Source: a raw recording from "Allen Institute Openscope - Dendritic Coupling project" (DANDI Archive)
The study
Awake, head-fixed mice, free to run on a wheel, watch Gabor-patch sequences or natural movies to which they were habituated; later sessions violate the patterns. A two-photon mesoscope records two depths of visual cortex at once, to ask whether coupling between apical dendrites and cell bodies depends on how well visual input matches predictions.

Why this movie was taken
It is one excerpt of many, not chosen for its content. Female mouse 621603 (Rbp4-Cre;Camk2a-tTA;Ai93, 157 days), lateromedial visual area; GCaMP6f in layer 5 pyramidal neurons, brighter when calcium rises. Left: nominal 20 µm, aimed at apical dendrites; right: 375 µm, aimed at cell bodies. Contrast is fixed but set separately per panel; bright cells can ghost at the same spot in the other panel. Forward movies: 'flower' 0.7-9.7 s, 'Touch of Evil' 10.7-19.8 and 20.8-29.8 s, 'worms' 30.8-39.8 and 40.8-44.4 s, with 1 s blanks between. The mouse runs mostly at about 0-18 s and 31-40 s (2.2 s means up to 48 cm/s). Motion-corrected and denoised; three raw frames averaged per frame, about 0.28 s apart, 44.41 s in total. Scale not recorded; horizontal bands are unexplained.

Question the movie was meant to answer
Does fluorescence change in either plane, where and when, and is any change related to the movies, the running or the other plane?

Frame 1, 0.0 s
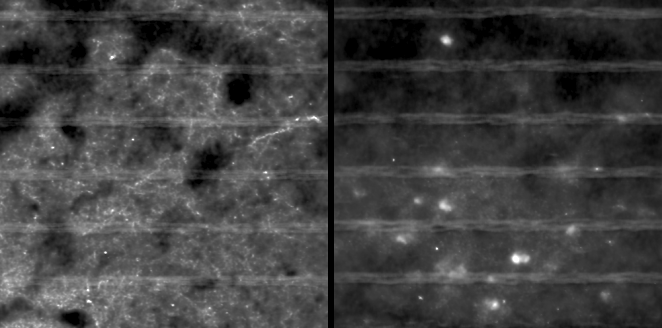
Layer 5 pyramidal neurons in the mouse's lateromedial visual area are being sampled at their two ends. Each cell body sits deep in cortex and sends an apical dendrite toward the surface, where it branches into a tuft. From other work, tufts in layer 1 receive much long-range feedback, whereas basal dendrites and the perisomatic region receive more local and feedforward drive. Back-propagating spikes and dendritic calcium spikes can link the two compartments, and running can raise activity in both. The experiment asks whether that coupling depends on how well visual input matches prediction; this excerpt uses familiar, forward movies.

At this moment 'flower' has not yet started, and the mouse is running slowly (mean 6 cm/s over the first 2.2 s). In the superficial plane, fine GCaMP6f-labelled processes form a dense mesh, probably tuft branches with some axons, interrupted by dark gaps that are probably blood vessels. One longer process stands out toward the edge. In the deep plane, about a dozen compact bright patches, probably cell bodies, stand above dim neuropil. They may be active, or simply hold more indicator or resting calcium; one frame cannot separate these. The tiniest deep pinpoints each lie under a bright superficial spot at the same small offset, so they are probably ghosts rather than cells. Nor does one frame show which tuft belongs to which cell body, so matching positions across the planes would not establish coupling.

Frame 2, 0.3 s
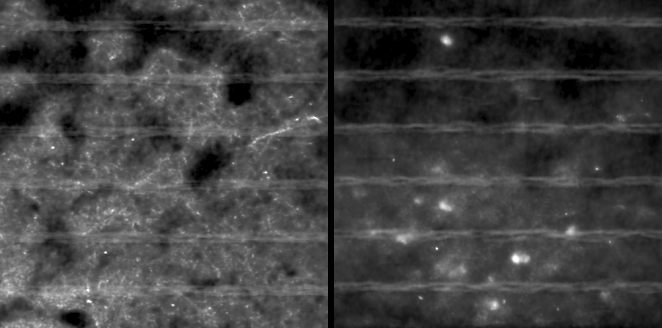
The layer 5 neurons show no clear calcium event in either plane during this blank before 'flower', although the mouse is running. The same deep cell bodies remain bright at nearly the same level, and the superficial mesh and its long process keep their pattern. The apparent local changes among the deep cells follow the horizontal bands as they shift across the tissue, so they should not be read as activity.

In other work, GCaMP6f fluorescence after a single spike falls substantially within a few hundred milliseconds. Cells that stay bright across two frames are therefore either firing repeatedly or, just as plausibly, have high resting calcium or strong indicator expression. A longer record is needed to decide. Running was already under way, so this steadiness does not test its effect: any gain change could have been established before the recording began. For now, this pair of frames offers a short pre-movie reference, with no dendrite–soma co-activation to interpret.

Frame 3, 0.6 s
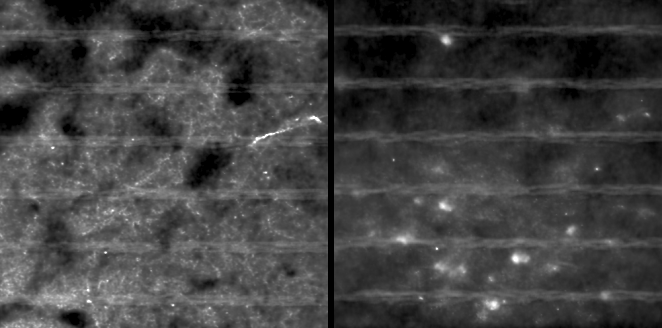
One superficial process, probably a layer 5 tuft branch, now shows a likely calcium rise: the long process noted earlier brightens along its whole visible length within one frame, while the mesh around it keeps its pattern. That selectivity argues against a focus shift or a field-wide effect of running. Calcium entering the whole segment together would fit a back-propagating burst or a dendritic calcium spike. A branch-restricted NMDA spike, or firing in an axon, remains possible, although in primary visual cortex only about 3% of layer 5 tuft transients were branch-specific (PMC6974354).

In the deep plane, the brightest persistent cell bodies do not change, but two dimmer soma-like patches in the lower part of the field brighten in the same frame. They show that somata are active at this moment; one coincidence does not make either of them the parent, which may lie outside the field. A small deep spot also brightens at the position of the process's outer tip, but this is probably a ghost from the superficial plane, not coupled activity.

This averaged frame lies close to 'flower' onset, so a visual trigger cannot be assigned.

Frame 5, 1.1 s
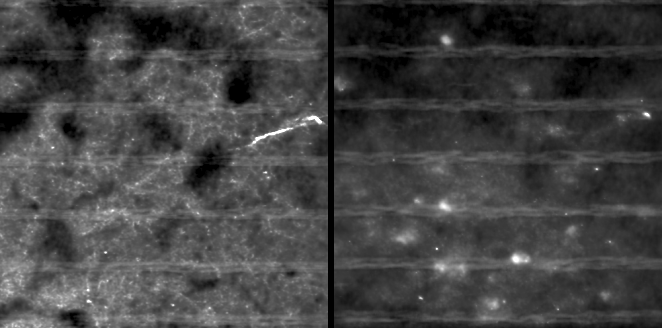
The single active superficial process, probably a tuft branch, keeps accumulating calcium: GCaMP6f brightens steeply along its whole visible length to 0.8 s and is near its peak at 1.1 s. In other work, this indicator peaks within roughly 100 ms of a single spike and then decays, so a climb of about half a second more likely reflects repeated firing or prolonged calcium entry, such as a burst with dendritic plateaus. An axon firing a train would look similar.

'Flower' is now on, but the rise began around or before its onset, and the surrounding mesh does not join in. That gives no sign of a broad response to the movie or to running.

The deep spot at the process's outer tip brightens in step with it, supporting a ghost. Yet the equally bright shaft leaves no clear counterpart, so a deep neurite is not excluded.

Several deep cells fire around the process rather than with it. One lower soma peaks at 0.8 s and is already falling by 1.1 s; a grainy soma-sized patch to the right brightens at 0.8 s and is fading; and a soma cut by the left edge rises through 0.8 and 1.1 s. The left-edge cell comes closest to the process in time, but with this many cells active a single overlap cannot name a partner.

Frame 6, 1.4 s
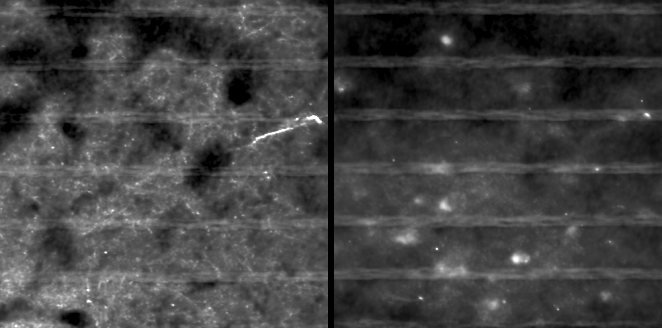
The active superficial process, still probably a tuft branch, has stopped gaining calcium: its whole visible length remains bright at 1.4 s but looks slightly thinner and more broken than at 1.1 s. The climb has therefore probably given way to a plateau or early decay, as extrusion and buffering begin to match calcium entry. Saturation of the brightest segment could hide a small change either way. The tip's deep counterpart also shrinks a little, again tracking the superficial signal as a ghost would.

In the deep plane, the grainy soma-sized patch near the field's right side continues to dim. Its decline over three successive frames fits the decay of a small somatic transient that peaked at 0.8 s, ahead of the branch's own peak, so it does not establish a link. The soma at the left edge has also just passed its maximum, alongside the branch, while a broader patch left of centre is brightening now. The brightest cell bodies hold steady, and the superficial mesh shows no shared response to 'flower' or running.

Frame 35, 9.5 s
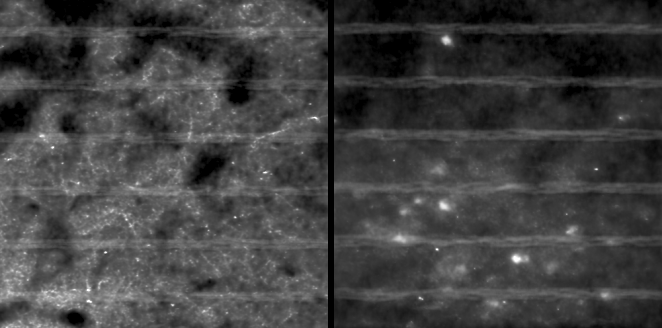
Layer 5 firing moves through several cells and branches while 'flower' plays and the mouse speeds up. The most conspicuous event is in the brightest pair of deep somata, so far taken as steady: both jump between 2.2 and 2.5 s, peak near 2.8 s and decay over 2-3 s, probably after sustained firing. Their persistent brightness therefore includes cells that do burst. Another soma, near the middle of the field, fires at 5.6-5.9 s and has cleared within about 2 s. By 9.5 s the soma beside one of the steady cells has begun to brighten.

The long superficial process is back to its starting brightness by about 2.2 s and to a thin, dim line by about 4.5 s, although 'flower' and running continue. The deep spot at its tip goes with it, as a ghost would.

Other superficial branches then act in groups. Two well-separated segments light together near 2.0 s and again at 5.6-5.9 s. Four more, spread across the central and lower-left mesh, rise together from about 6.7 s, peak at 7.0-7.5 s and fade by about 8.7 s. Such synchrony fits calcium spreading through one tuft, or a few co-active tufts or axons, better than independent local inputs. In primary visual cortex, branches of one layer 5 tuft are highly correlated (PMC6974354).

The 5.9 s soma coincides with the second firing of the first pair of segments, but barely brightens at their earlier one, so no dendrite-soma pair is established.

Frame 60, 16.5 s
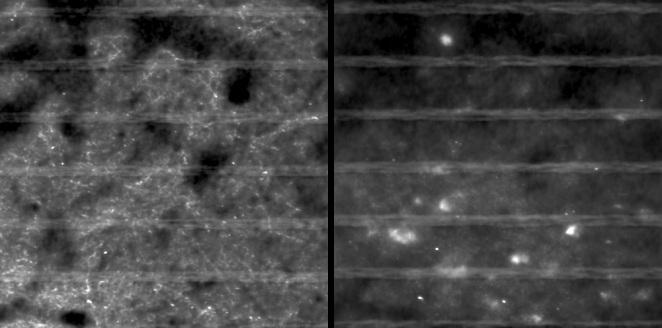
Layer 5 somata take turns firing as 'flower' gives way to 'Touch of Evil'. The soma beside a steady cell peaks near 9.8 s, in the blank. A soma just below the uppermost steady cell follows, climbing from 10.0 s to a saturated peak at 10.6 s and fading by about 12 s. The long superficial process fills again at almost the same time, from 10.3 s with a peak at 10.6-10.9 s, and so does the deep spot at its tip. That soma was silent when the process filled at 1.1 s, so it is not a consistent partner. Both fillings lie within about half a second of a movie onset, a possible but unproven trigger.

Later, at least two layer 5 cell bodies, well apart in the deep plane, undergo clear, nearly synchronous calcium transients. Both brighten sharply between 15.4 and 15.6 s; the broader patch, perhaps adjoining cells or a soma with proximal dendrites, climbs further by 15.9 s, and both have faded substantially by 16.5 s. This fast rise and slower decline fits brief spike bursts followed by calcium clearance. A third soma-like cell below them peaked at 15.1 s and was falling by 15.6 s, so activation is staggered across cells.

Tufts show no matching surge: scattered short segments flicker between 11 and 15 s, and the superficial plane is almost quiet as the somata peak. The pair fires about 5 s into 'Touch of Evil', during running, so shared visual input is possible; the movie's second showing will test it.

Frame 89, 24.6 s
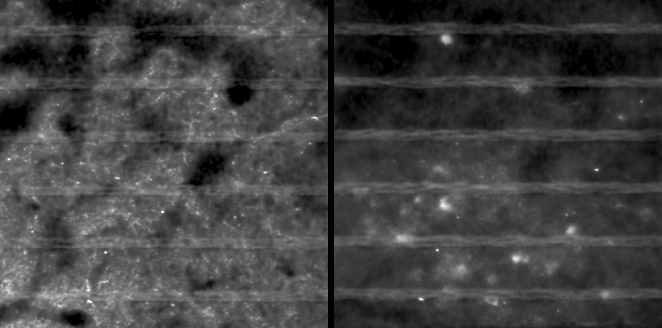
Layer 5 firing in the deep plane continues after the main running bout has ended, passing from cell to cell. The soma beside a steady cell fires again at 18.2 s as running slows. A cell beside the bright pair follows at 19.3 s, and the lower soma that led the 15.9 s pair is active again at 19.8 s. A soma near the left edge that had been dark then gives one of the brightest events so far, saturated at 20.4-20.7 s, in the blank between movies, and fades over about a second. The soma beside the steady cell is brilliant again at 23.2 s and fades almost completely by 24.0 s, as calcium is cleared after a probable spike burst. A fainter patch toward the upper edge peaks near 23.7 s. None has an obvious bright superficial source, so running is not required and ghosting is unlikely. Bursts in a blank also show that a movie is not required.

The pair from 15.9 s stays at lower levels.

Short superficial segments flicker near 18 and 20 s, after which the superficial plane falls almost silent from about 21 s while somata keep firing. The mesh itself keeps its pattern, so the missing transients are better read as low activity in these branches than as a depth shift. Both running and tuft events are sparse here, but one such stretch cannot tie them together.

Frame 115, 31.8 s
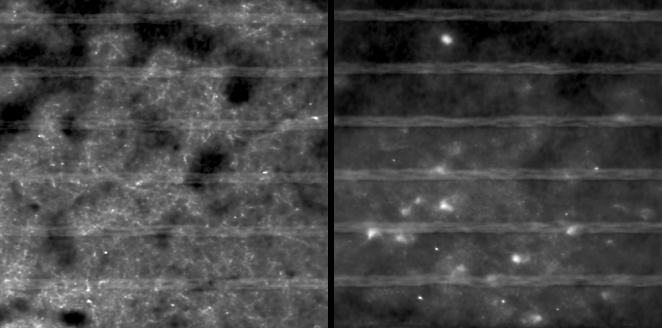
The superficial plane breaks its silence with one of its largest events so far, while the mouse is slow and the second 'Touch of Evil' is playing. Five or more branch segments, spread from the upper mesh past both sides of the central vessel, begin together at about 27.4 s, peak at 27.9 s, rise again near 29.6 s and stay visible until 30.4 s. Such synchronous segments probably belong to one tuft or a few tufts, with calcium entering widely; co-active axons remain possible. A soma at the left edge of the deep field is active over the same stretch, with peaks at 27.9 and 29.3 s. It is a candidate partner only, because such overlaps are expected by chance among so many active cells.

Somata fire in a run before this. One near the lower edge bursts at 26.0 s, the uppermost bright soma swells at 26.5 s, and at 26.8-27.1 s at least three more brighten together, including one left of the steady cells. Two neighbours near the bright pair follow at 29.6-29.9 s. The pair that fired at 15.9 s stays quiet at 26.0 s, the same moment of the repeated movie, so that event was not a reliable response to it.

Three somata then fire around the onset of 'worms'. The soma beside the steady cell begins to rise at 30.7 s, peaks at 31.0 s and is mostly faded by 31.8 s. A soma near the lower edge peaks around 31.3 s, while one to the left of the steady cells climbs gradually and stays bright at 31.8 s. Visual onset or quickening running could contribute, but the first of them was already rising as the movie began.

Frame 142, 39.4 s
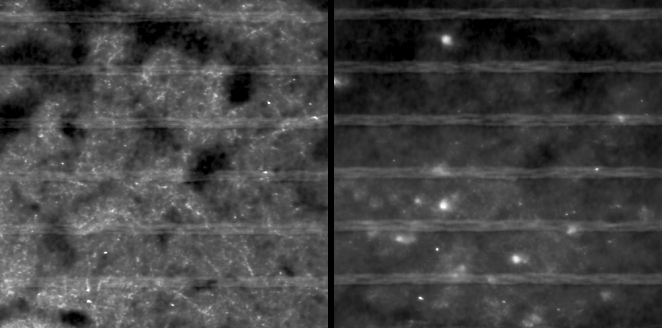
Layer 5 somata fire in a dense sequence through the first 'worms' showing while the mouse runs, then fall quiet before it ends. The soma left of the steady cells and the one near the lower edge peak together at about 32.7 s. The broader patch, part of the earlier 15.9 s pair, follows at 33.2-33.5 s. A soma above the steady cells, dark until now, gives the strongest event of the stretch at 34.1-34.9 s, and another part of the broader patch fires near 35.8 s. At 36.9 s the left soma and the lower-edge soma burst together again, joined by two others, so these two share a rhythm that suggests common input.

By 38.0 s most of these cells are dim, although the movie and running both continue. Neither alone sustained their firing; an onset response that adapts, or matches to particular moments of the movie, remains possible. A cell cut by the field's left edge then brightens from 38.8 to 39.4 s.

Superficial activity is comparatively weak. Two short neighbouring processes light at about 34.1-34.4 s, at the same time as the strong soma but elsewhere in the field, and so not as its ghost. That is a single coincidence, not evidence of coupling. Short processes on both sides of the upper vessel brighten around 38.3-38.5 s and fade, with no visible somatic partner. The mesh otherwise keeps its pattern, so running has neither silenced the tufts nor recruited them broadly.

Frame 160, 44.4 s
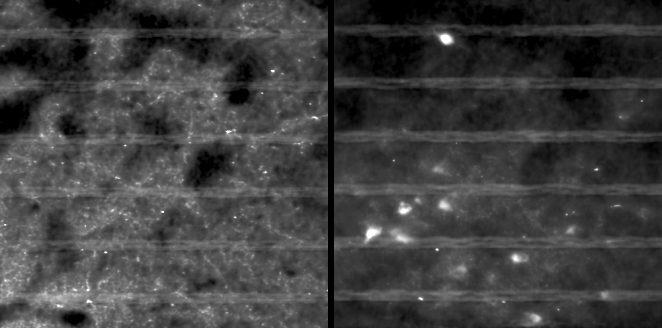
Superficial branches now fire together with almost no somatic activity. From about 39.7-39.9 s, as 'worms' ends and running slows, five or more segments light at once, some radiating from a branch point below the central vessel and others well apart. They peak at about 40.2 s in the blank and fade by 40.8 s. This fits calcium invading one branching tuft, perhaps with others or with axons. No deep soma shows a clear matching transient. In primary visual cortex nearly every tuft event also appears in its soma (PMC6974354), so the parent probably lies outside the deep field. A compact deep spot under the branch point is probably a ghost.

A small group of neighbouring layer 5 cell bodies later fires in sequence while 'worms' plays again, after most running has stopped. The leftmost is bright at 43.0 s and dims. Two beside it jump by 43.6 s and peak at about 43.9 s; one then fades while the other is still bright at 44.4 s, when the leftmost has risen again. This fits separate spike bursts in a partly shared local ensemble, and running is not required. The soma near the lower edge peaks at 42.7 s and again at 43.9 s.

The leftmost and lower-edge cells peak about 2 s after 'worms' starts, as they did in its first showing, and the broader patch follows within a second in both. That is compatible with a visual response, but these cells also fired together at other moments.

The uppermost persistently bright soma brightens strongly from 41.3 s to the end. Short superficial neurites near the right edge are bright at 43.0-43.6 s, then fade, with no matching deep partner: still no demonstrated dendrite-soma coupling.

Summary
Layer 5 pyramidal neurons receive input at both basal dendrites and superficial tufts, and GCaMP6f reports calcium entering either compartment. Here both planes were active throughout, but in different ways. In the superficial plane, one long process, probably a tuft branch, filled along its visible length near 1.1 s, was back to its starting level by about 2.2 s, and filled again near 10.8 s. Groups of separated segments lit together at about 7.3, 27.9 and 40.2 s, as expected if calcium spreads through whole tufts rather than single branches. Between about 21 and 27 s the plane was almost silent.

About two dozen deep somata fired transients, most of them brief, at scattered times. Examples include the bright pair at 2.8 s, single cells at 10.6, 20.6, 26.0 and 34.5 s, and two distant cells at 15.9 s. One soma beside a steady cell fired repeatedly, near 9.8, 18.2, 23.2, 31.0 and 43.9 s. Its bursts fell to half in about 0.6 s, slower than the 0.14-0.35 s half-decays reported for GCaMP6f after visual responses (PMC4177405), which fits trains rather than single spikes. The "steady" bright somata are mixed: some changed little, but the bright pair and the uppermost cell clearly had transients.

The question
Partly answered. Fluorescence clearly changes in both planes, in local and asynchronous events from start to finish.

Movie locking is weak. Across the two 'Touch of Evil' showings, somatic traces agreed no better than at unrelated times, and the 15.9 s pair did not repeat near 26.0 s. The repeatedly firing soma did not repeat at matching moments either. Across the two 'worms' showings agreement was slightly better: three or four cells fired about 2-3 s after each onset. That rests on only 3.6 s of repeat, and most of them also fired at other times.

Running was not required in either plane: large events came both at high speed and nearly at rest. Neither plane's activity tracked the 2.2 s mean speed clearly, but one excerpt has little power to show modulation.

No dendrite-soma pair was established. Coincidences occurred, for example near 5.9, 28 and 34.4 s, but none exceeded what time-shifted traces produce. The 40.2 s tuft-like event had no somatic counterpart in view. In primary visual cortex nearly all tuft events appear in the soma (PMC6974354), so the parent cells probably lie outside the deep field, and coupling is not excluded. Compact deep spots in step with superficial ones, as at the tip of the long process, are best read as ghosts because many static spots share the same offset; the lack of a ghost under the equally bright shaft remains unexplained.

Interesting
1. Several separated superficial segments fired together at 7.3, 27.9 and 40.2 s, a different set dominating each time, and the last peaked in a blank as running slowed. They are probably pieces of one tuft, or a few tufts, firing globally. I am confident in the synchrony and moderately confident in the tuft reading. Trace sparsely labelled cells through both depths, and test whether the same segments recur together all session.

2. The soma left of the steady cells and one near the lower edge fired together at about 27, 32.7, 36.9, 43 and 44 s. They could be a recurring ensemble with shared input. Their correlation was high (0.80), but it was the best of many pairs in a short record, so confidence is low to moderate. Test it over the whole session, then stimulate one cell holographically.

3. These two cells peaked about 2 s into both 'worms' showings, and the broader patch fired within a second afterwards in both, at about 2.5 and 3.1 s. They may prefer that moment of the movie, with running not needed the second time. Confidence is low. Repeat the clip many times with neuropil correction and shuffled frames.

